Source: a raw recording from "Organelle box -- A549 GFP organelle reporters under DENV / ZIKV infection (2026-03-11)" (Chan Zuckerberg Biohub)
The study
Live A549 human lung adenocarcinoma cells, each well carrying one GFP-tagged organelle marker, were imaged in 3D on a spinning-disk confocal with Dengue virus, with Zika virus, or uninfected (two control wells). For this marker there are 9 Dengue, 9 Zika and 17 control fields.

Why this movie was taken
It is one field of the Zika well (D6) in a systematic collection, not chosen for what it shows, and may be uneventful. Left panel: GFP-tagged GOLGA2, a Golgi apparatus marker, as a maximum projection that may not span the cells' whole depth; gamma 0.7, fixed contrast, brightest parts can saturate. Right panel: label-free phase of the same field, one plane. Scale 0.353 µm per pixel. Only 4 frames, at 0, 6, 12 and 18 h after the first; filming began a few hours after virus was added, exact delay and dose not given. No channel reports which cells are infected. Cells can move, divide or detach unseen between frames. Bleaching, drift and focus are uncorrected. Fields of one well may overlap and are not independent replicates.

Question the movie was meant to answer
Do the distribution and brightness of the Golgi marker, and the shape and number of the cells, change over 18 h in a Zika-exposed well, and if so how, compared with uninfected and Dengue wells?

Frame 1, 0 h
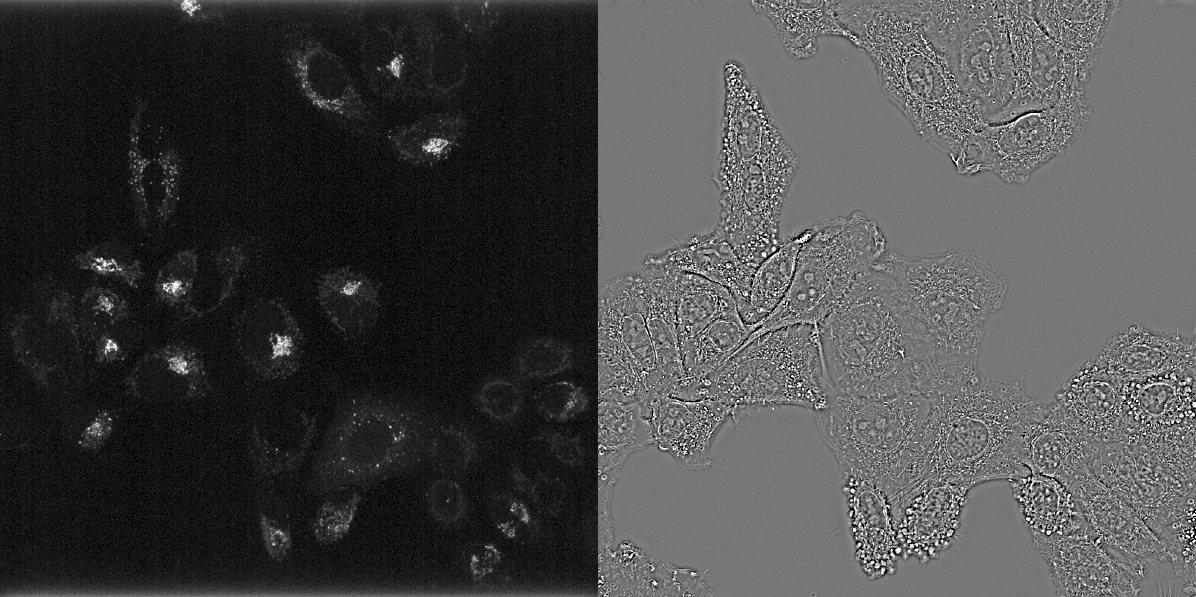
These A549 cells carry GFP on GOLGA2 (GM130), a cis-Golgi matrix protein that helps tether vesicles arriving from the ER and link stacks into a ribbon. In interphase, dynein normally carries Golgi membranes along microtubules toward the centrosome, so the ribbon gathers beside the nucleus. Zika is known to replicate on ER membranes and bud into the ER; its particles then pass through the Golgi and mature as furin cleaves prM in the trans-Golgi. The experiment asks whether that load, or the cell's response to it, disperses or dims the Golgi.

The cells already differ at this first time point. Many hold a compact, knotted juxtanuclear Golgi, as in the cluster on the left, consistent with an intact ribbon. The spindle-shaped body above them holds two nuclei, so it is either one binucleate cell or a tightly apposed pair, and separate GOLGA2 puncta flank them instead of a ribbon. A large spread cell lower down has sparse dots on a diffuse background. Others show only a faint perinuclear haze, perhaps from low expression or a Golgi outside the projected depth. In phase, the cells are mostly flat and attached in islands, though several are packed with refractile granules, probably lipid droplets or vesicles. Scattered Golgi could reflect early infection, stress or ordinary variation in this line; without an infection reporter or a pre-virus frame, this is only the baseline.

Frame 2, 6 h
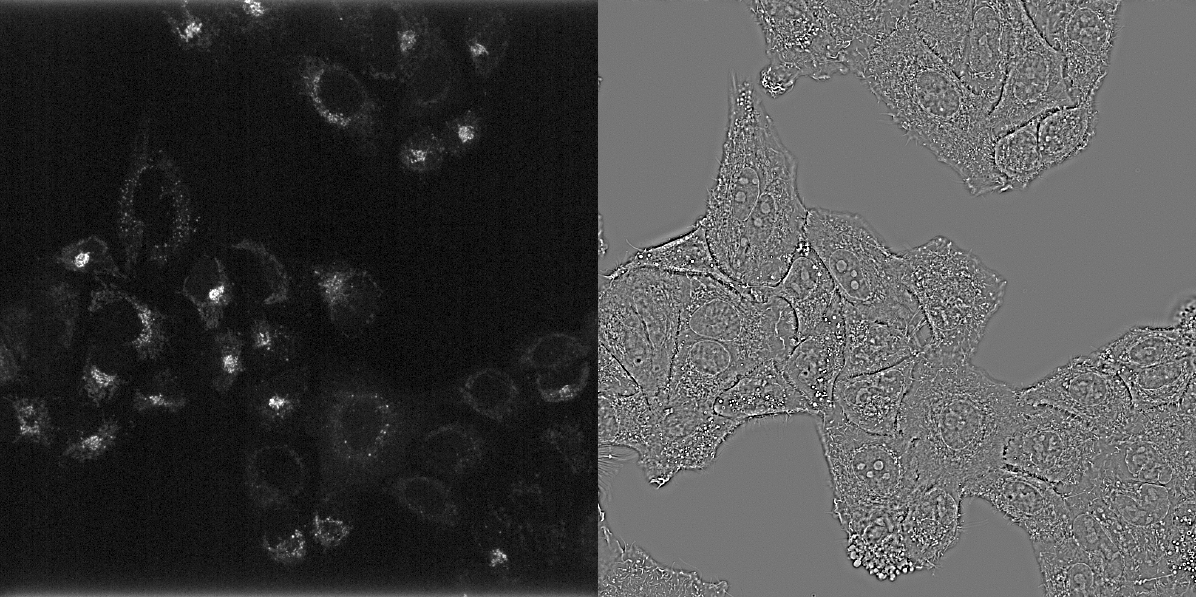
Some cells here have probably divided and rebuilt their Golgi within the interval, so infection has not visibly stopped growth. At the tip of the upper-right island, one cell with a single GOLGA2 cluster has given way to two small, adjoining cells, each with its own compact Golgi. The large cell beside the left cluster seems to have done the same. Mitosis itself fell between frames; in other work, CDK1 phosphorylates GM130 as the ribbon disassembles, and daughters reassemble it near their centrosomes.

Elsewhere the changes run both ways. A neighbour at the island's edge has loosened its compact Golgi into fine puncta, and a cell in the left cluster carries an arc of fragments along its nucleus, yet others remain tight. The spindle-shaped and large spread cells keep scattered puncta, so theirs is not a brief mitotic state. Several granule-filled cells have flattened and look less granular, though one at the lower edge remains a refractile mass. This mixture suggests ordinary turnover and remodelling more than uniform Zika-driven dispersal, but infection of individual cells remains unknown.

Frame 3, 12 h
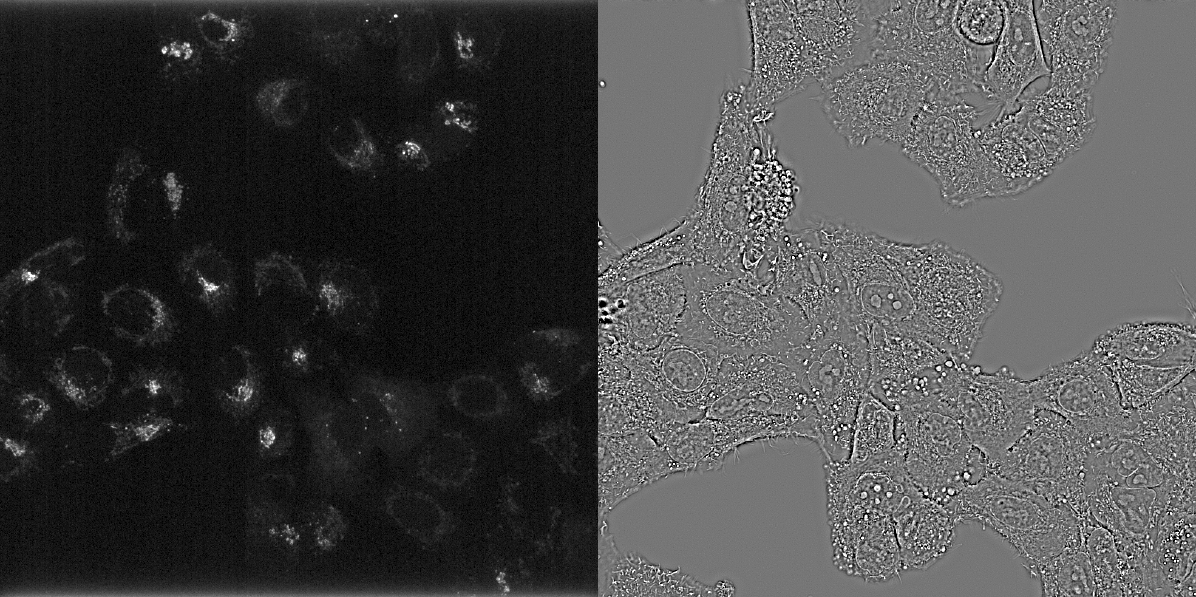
The cells are still dividing and remodelling individually, with no Golgi collapse across the field. The large spread cell, which had one nucleus and weak GOLGA2 at 6 h, has been replaced by two adjoining flat cells with the same diffuse, dot-poor signal. It has probably divided, so its dim Golgi pattern passed to both daughters. Phase-bright droplets ring the outer borders of this pair; they could be blebs, lipid or vacuoles.

Beside the spindle, one of the two cell bodies there has probably contracted into a granular, refractile mass with a dense GOLGA2 patch instead of scattered puncta, through stress or early death, though a cell may have moved in. A second dark, refractile body has appeared at the edge of the left cluster.

Other changes look like recovery. The edge cell that loosened its Golgi at 6 h is drawing it together again. The refractile mass at the lower edge has given way to flat cells whose GOLGA2 clusters lie in the same place, so that cell probably respread rather than detached. In the upper island a cell has rounded to about 17 µm over a few bright GOLGA2 dots, consistent with mitotic Golgi disassembly, although death is possible. The left cluster keeps both compact ribbons and perinuclear arcs.

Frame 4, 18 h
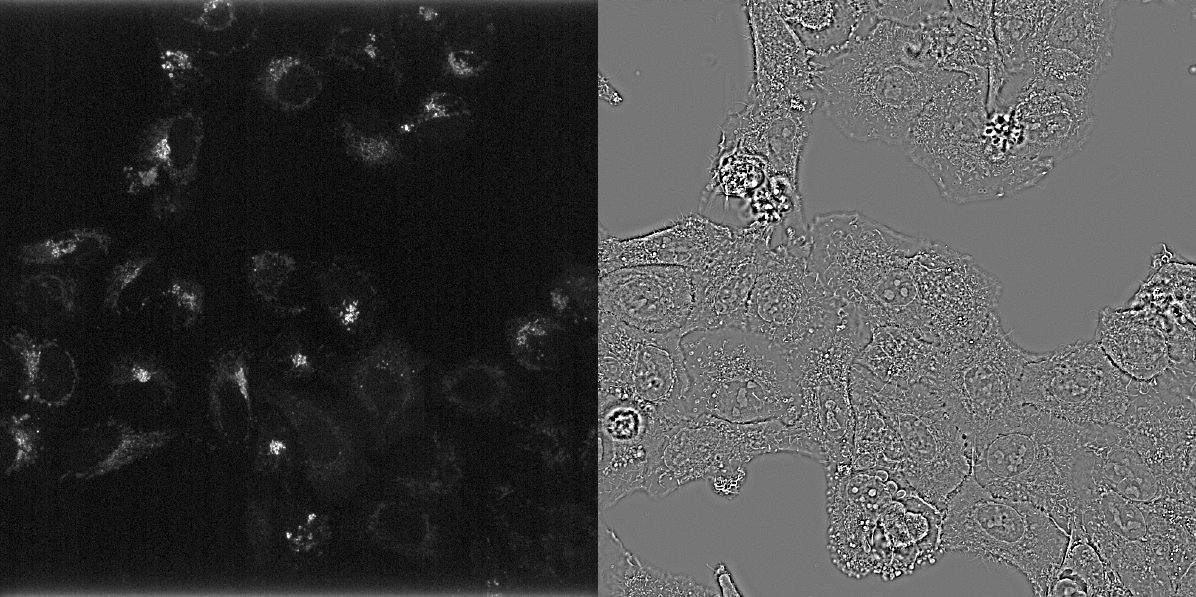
Damage now shows in more cells, but the Golgi still does not disperse across the field. The spindle has largely collapsed: two refractile bodies lie in its place, one overlying a clump of GOLGA2, and probably both of its cell bodies have contracted. A flat cell with a compact juxtanuclear Golgi now sits against them; it probably moved in from the upper island, although a survivor regathering its Golgi is possible. At the tip of the upper island, one cell, perhaps one of the two small neighbours, has shrunk into a refractile clump holding only small GOLGA2 puncta. A round refractile body lies in the left cluster, and a dense, granular cell has entered at the right edge. In the lower group, two GOLGA2 patches have become one set of separate bright dots on a rounded mass bordered by large vacuoles. A neighbour may have been engulfed or may be dying there; Zika-driven vacuolation remains only a possibility.

Other cells look healthy. The edge cell's Golgi is compact again, the two dim daughters have spread and lost their bordering droplets, and several flat cells keep tight ribbons, so damage and Golgi scattering are not uniformly coupled. The rounded cell in the upper island is gone, with flat cells and compact Golgi clusters in its place, which favours completed mitosis without proving it.

Late, patchy injury would fit infection reaching only some cells, but crowding or imaging stress could also cause it, and this field alone cannot decide.

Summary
GOLGA2 marks the cis-Golgi, which interphase cells normally gather along microtubules beside the nucleus. Zika is known to assemble in the ER and send particles through this organelle. At 0 h the A549 cells already differed: many held compact ribbons, a binucleate or paired spindle and a large spread cell had scattered puncta, and several cells were full of refractile granules. By 6 h some cells had probably divided and rebuilt compact Golgi, many granule-filled cells had flattened, and other cells had loosened their Golgi into arcs or puncta. At 12 h the dim spread cell had probably divided, a loosened Golgi was tightening again, a rounded cell was probably in mitosis, and refractile bodies had appeared beside the spindle and in the left cluster. By 18 h the spindle had collapsed into refractile bodies, similar bodies lay in both the upper island and the left cluster, and the lower group held a vacuole-bordered rounded mass carrying separate GOLGA2 dots. Flat cells elsewhere stayed attached, and some kept tight ribbons. The Golgi was therefore remodelled cell by cell, while damage appeared late and in patches.

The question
The movie answers partly. Individual cells change Golgi layout in both directions, but there is no field-wide dispersal. Total GOLGA2 signal over cells is nearly constant (about 2% lower at 18 h); because cell cover grows from about 57% to 72% of the field, signal per covered area falls about 22%. In three uninfected fields it falls about 1 to 18%, so spreading and bleaching may explain most of this. Two GOLGA2 clusters at the lower right seem to disappear, but the group drifts toward and past the field edge. Cell shape changes more clearly. Strongly refractile area rises from about 120 to 890 µm² here and from 120 to 700 µm² in another field of the Zika well; it does not rise from 0 to 18 h in the three uninfected fields, and one Dengue field shows a smaller rise that peaks at 12 h. In other A549 cultures, Zika-induced rounding begins about 24 h after infection [PMC9431523], so early cytopathic effect is plausible. Uninfected fields also contain dim, diffuse cells and granule-filled cells, so those features are not specific to Zika. Islands expand without obvious net loss, although unseen division, movement and detachment prevent a reliable count. The two Zika fields share one well and infected cells are unmarked, so no individual change can be assigned to virus.

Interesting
1. The large spread cell keeps weak, diffuse GOLGA2 with sparse dots at 0 and 6 h; two adjoining dim cells occupy its place by 12 h and remain at 18 h. They are probably daughters inheriting low expression or poorly membrane-bound marker. An uninfected spindle cell with the same pattern also gives way to two dim cells, which argues against a Zika effect. Confidence is moderate. Frequent imaging would establish lineage, and endogenous GM130 and giantin staining would reveal whether their ribbons are truly scattered.

2. Granules become sparser in several cells between 0 and 6 h. Zika promotes lipophagy and shrinks lipid droplets in hepatoma cells by 24 h [PMC9667116], but granular cells also become smoother in an uninfected field, so recovery from handling is at least as likely. The loss is fairly clear but its cause is not. Lipid-droplet dye and an LC3 reporter would separate these.

3. The lower group goes from flat cells with two GOLGA2 patches at 12 h to a rounded mass with one set of bright dots, bordered by large vacuoles, at 18 h. Engulfment of a neighbour, or virus-linked vacuolation and death, could explain this; vacuoles of ER origin are reported in other Zika-infected cell types [PMC7697661]. The change is clear, the mechanism a guess. A membrane dye in 3D, LAMP1, a death dye and Zika envelope staining would test it.

